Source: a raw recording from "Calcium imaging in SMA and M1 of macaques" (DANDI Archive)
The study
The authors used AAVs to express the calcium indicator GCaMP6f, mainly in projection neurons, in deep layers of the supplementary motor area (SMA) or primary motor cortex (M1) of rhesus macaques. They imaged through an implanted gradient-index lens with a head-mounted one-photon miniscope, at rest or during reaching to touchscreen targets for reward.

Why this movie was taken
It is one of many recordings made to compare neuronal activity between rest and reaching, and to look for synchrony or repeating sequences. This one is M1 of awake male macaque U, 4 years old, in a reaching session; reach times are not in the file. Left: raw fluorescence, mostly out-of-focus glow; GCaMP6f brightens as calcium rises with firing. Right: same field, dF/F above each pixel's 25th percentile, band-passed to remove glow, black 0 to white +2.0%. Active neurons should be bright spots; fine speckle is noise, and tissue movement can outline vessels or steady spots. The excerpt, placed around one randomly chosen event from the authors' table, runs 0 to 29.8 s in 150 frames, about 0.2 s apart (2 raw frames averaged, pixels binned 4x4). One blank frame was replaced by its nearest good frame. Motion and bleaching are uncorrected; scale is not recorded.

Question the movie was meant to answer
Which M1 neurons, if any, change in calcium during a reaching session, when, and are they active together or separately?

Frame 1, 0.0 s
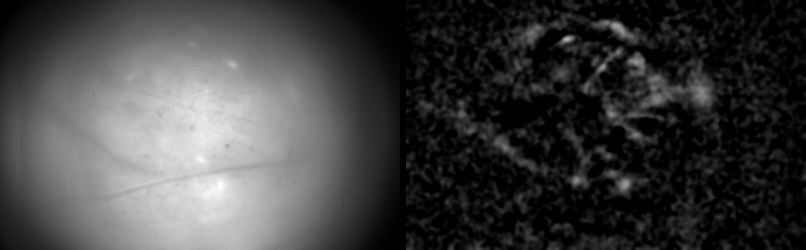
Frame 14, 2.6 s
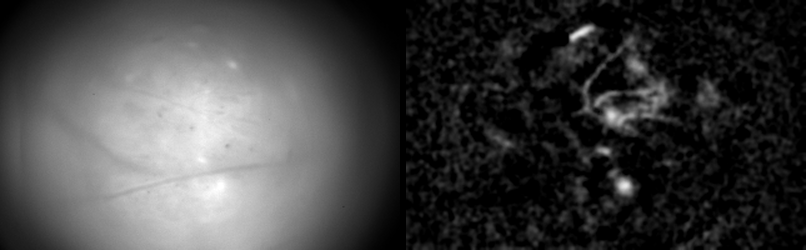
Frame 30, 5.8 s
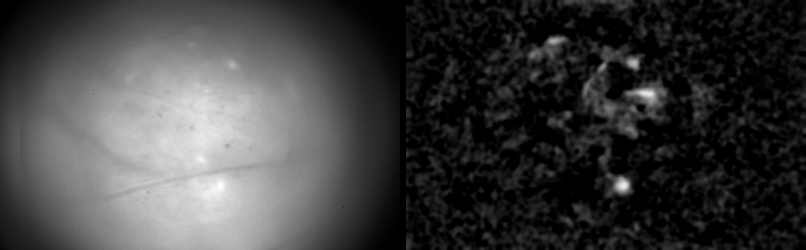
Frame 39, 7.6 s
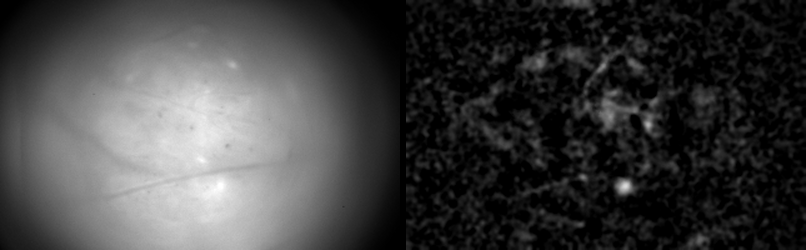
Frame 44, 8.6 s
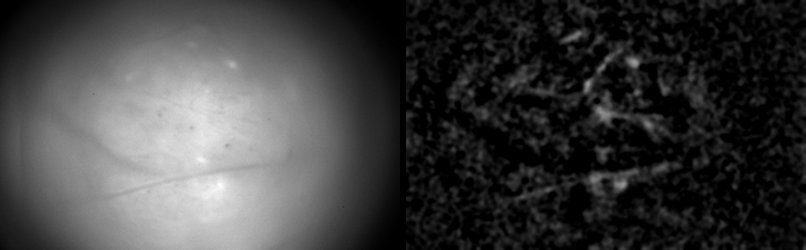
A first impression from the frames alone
A capillary seems to switch state: a steady bright line for about 20 s, then a dark band for several seconds. Seen: this segment is a thin bright line in nearly every sampled view from 0 to about 20.4 s. It breaks up at 21.2 s, and its place is mostly a dark band in views from about 22.8 to 28.8 s. Raw fluorescence also shows fine dark curved vessels better at 27.8-28.8 s, and a thin bright line partly returns by 29.8 s. The notes dated the darkening to 27.0 s, but the sheets suggest it begins several seconds earlier. Known: haemoglobin absorbs excitation and emission light, and red cells divide unevenly at capillary branches. Inference: the segment may have been poor in red cells for about 20 s, then refilled, as after a stall or rerouting at a branch. A slow focus change is the main rival. The 25th-percentile baseline sets the zero level but cannot by itself create a step.

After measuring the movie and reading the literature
Two brain capillaries seem to trade blood cells
Once in a 30-second movie of monkey motor cortex, a nearly invisible capillary filled, apparently with red blood cells, from one end, stayed dark for about 8 seconds and began clearing from the same end, while a capillary crossing it changed the opposite way at nearly the same times.

Not testable here, and said first: there is no plasma dye, the two vessels' connection is unseen, and only one event exists. The claim below covers one capillary and one crossing partner among eight traced paths, in one of six movies.

A slanting capillary in this motor-cortex field does change state. In raw fluorescence it is almost invisible for 20 s, then becomes a clear dark line. Its contrast moves from -0.86% (sd 0.11) to -1.95%; with ends excluded the step is -1.37%, against sd 0.10% for 150 random placements of the same path. The 'bright line' in the processed panel is largely a display effect, because its zero level lies in or near the vessel's dark state.

The best evidence for blood is movement along the vessel. Darkness enters at the upper right near 20.2 s and reaches the lower end about 1.4 s later (r = 0.98 over 13 positions). Near 29 s it begins to clear from the same end. Fine-structure contrast elsewhere is unchanged and shifts stay under 0.3 px, which fails the focus rival's own test. Other capillaries carry moving streaks, so passing blood is visible in this preparation. That the dark material is red cells is inferred.

A crossing capillary brightens near 20 s and darkens again at 29.0 s, and a map of this time course is dominated by these two lines with opposite sign. The simplest reading is that cells were diverted from one to the other. I put this at 60%.

Evidence against: the clearing spans 3-4 frames, with poor fits and none at the two lowest positions; the crossing vessel has no clean front and scattered onset times; the two traces correlate +0.27 before the event; three other thin vessels also darken later, though at other times. Streaks inside the dark segment were not resolved. The partner was chosen after the fact.

Processing: averaging two raw frames and binning 4x4 blur the edges but cannot make a travelling edge or a 45-frame state. The one replaced blank frame could shift a transition by about one frame. Excerpting matters more: it hides how long the pale state began before, whether the vessel fully recovers, and how often this happens. It was centred on a neural event, not on this one.

It did not recur in 0 of 5 other movies; in the one that seems to show the same field, with a moderate match of 0.34, the segment stays pale.

The source paper discards vessel-like profiles and does not discuss blood flow in the passages read. The nearest opened paper, PMC12340613, describes stalls with redistribution in mouse cortex; models allow alternating supply at branches. What is left as new is a single dye-free example in awake macaque, beside an implant.

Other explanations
1. Focus change (first reader's main rival). Its refutation test was run: fine-structure contrast is 0.0082 in frames 1-95, 0.0082 in 113-144, 0.0083 in 147-150 (sd 0.0001), the large vessel stays at -5.47%, the edge travels, and two crossing vessels change oppositely. For: later darkening of three other thin vessels. About 3%.
2. Lateral motion. Shifts under 0.3 px and similar in both states; correlation with the segment 0.25 and -0.18. Under 2%.
3. Baseline or band-pass artefact. Explains the apparent bright line; the step is in the raw panel. As cause of the step under 1%.
4. Calcium in a dendrite or axon. For: a thin line in GCaMP tissue. Against: a dark line below its surroundings, moving edge over more than a second. About 3%.
5. Narrowing and reopening of the vessel. Not separable at this resolution; possible upstream cause, about 15% as contributor.
6. Cells stationary during the dark phase (a stall of the dark column). For: banding and no streaks. Against: it arrives and leaves as a moving edge; a dense flowing train would look the same. About 30%, a sub-case of the best explanation.
7. Two independent capillary events. For: partner chosen after the fact, so the random-path test does not correct for selection; on-times differ by 1-3 frames or more by position; other vessels also change. Against: both transitions match in time and opposite sign. About 35%.

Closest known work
NEAREST, opened: PMC12340613. Awake mouse cortex, two-photon red-cell flux and oxygen around brief capillary stalls; measured neighbours lose little flux on average (4%), a few gain, discussed as redistribution. Same: transient capillary change with opposite change in some neighbours. Differs: mouse, dye; there flux stops, here a pale capillary fills with a visible front. Left as new: one dye-free example in awake macaque deep M1 with a filling edge and an opposite change in a crossing capillary.
PMC10495839 (opened): Bessel two-photon; most stalls under 8 s. Same time scale; stationary shadows, not filling fronts.
PMC6750893 (opened): mouse cortex measurements and simulation; alternating red-cell supply gives negatively correlated daughter velocities, transients little known. Same idea in simulation; no imaged switch in the passages read.
PMC9270315 (opened): model of self-sustained flow and haematocrit oscillation with a redundant vessel, citing earlier in vivo and in vitro oscillations (not opened).
PMC9036719 (opened): mouse miniscope and GRIN lens, red-cell streaks and non-perfused new vessels after injury, with dye; no switching in the passages read.
PMC8382832 (opened): macaque V1 microendoscopy; vessels used for alignment.
PMC7571285, PMC5114676 (not opened, abstracts): red-cell partitioning in artificial networks.

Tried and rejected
Focus, lateral motion and filter artefact tested and rejected as the main cause. Lagged correlation for moving cells: positive in hairpin and top vessel, inconclusive in the segment. Following the front past the branch: a bright slug at about frames 108-116 and darkening after about 120, not clean. Front in the crossing vessel: not shown. Other movies: 0 of 5; the first processing run gave no output and was redone.
Not run: a selection-corrected test of the two-vessel coincidence; which frame was the replaced blank one; the rest of the recording (only raw frames 1386-1685 of 4747 are here); speed in micrometres and relation to reaching (no scale or reach times). The last search was refused.

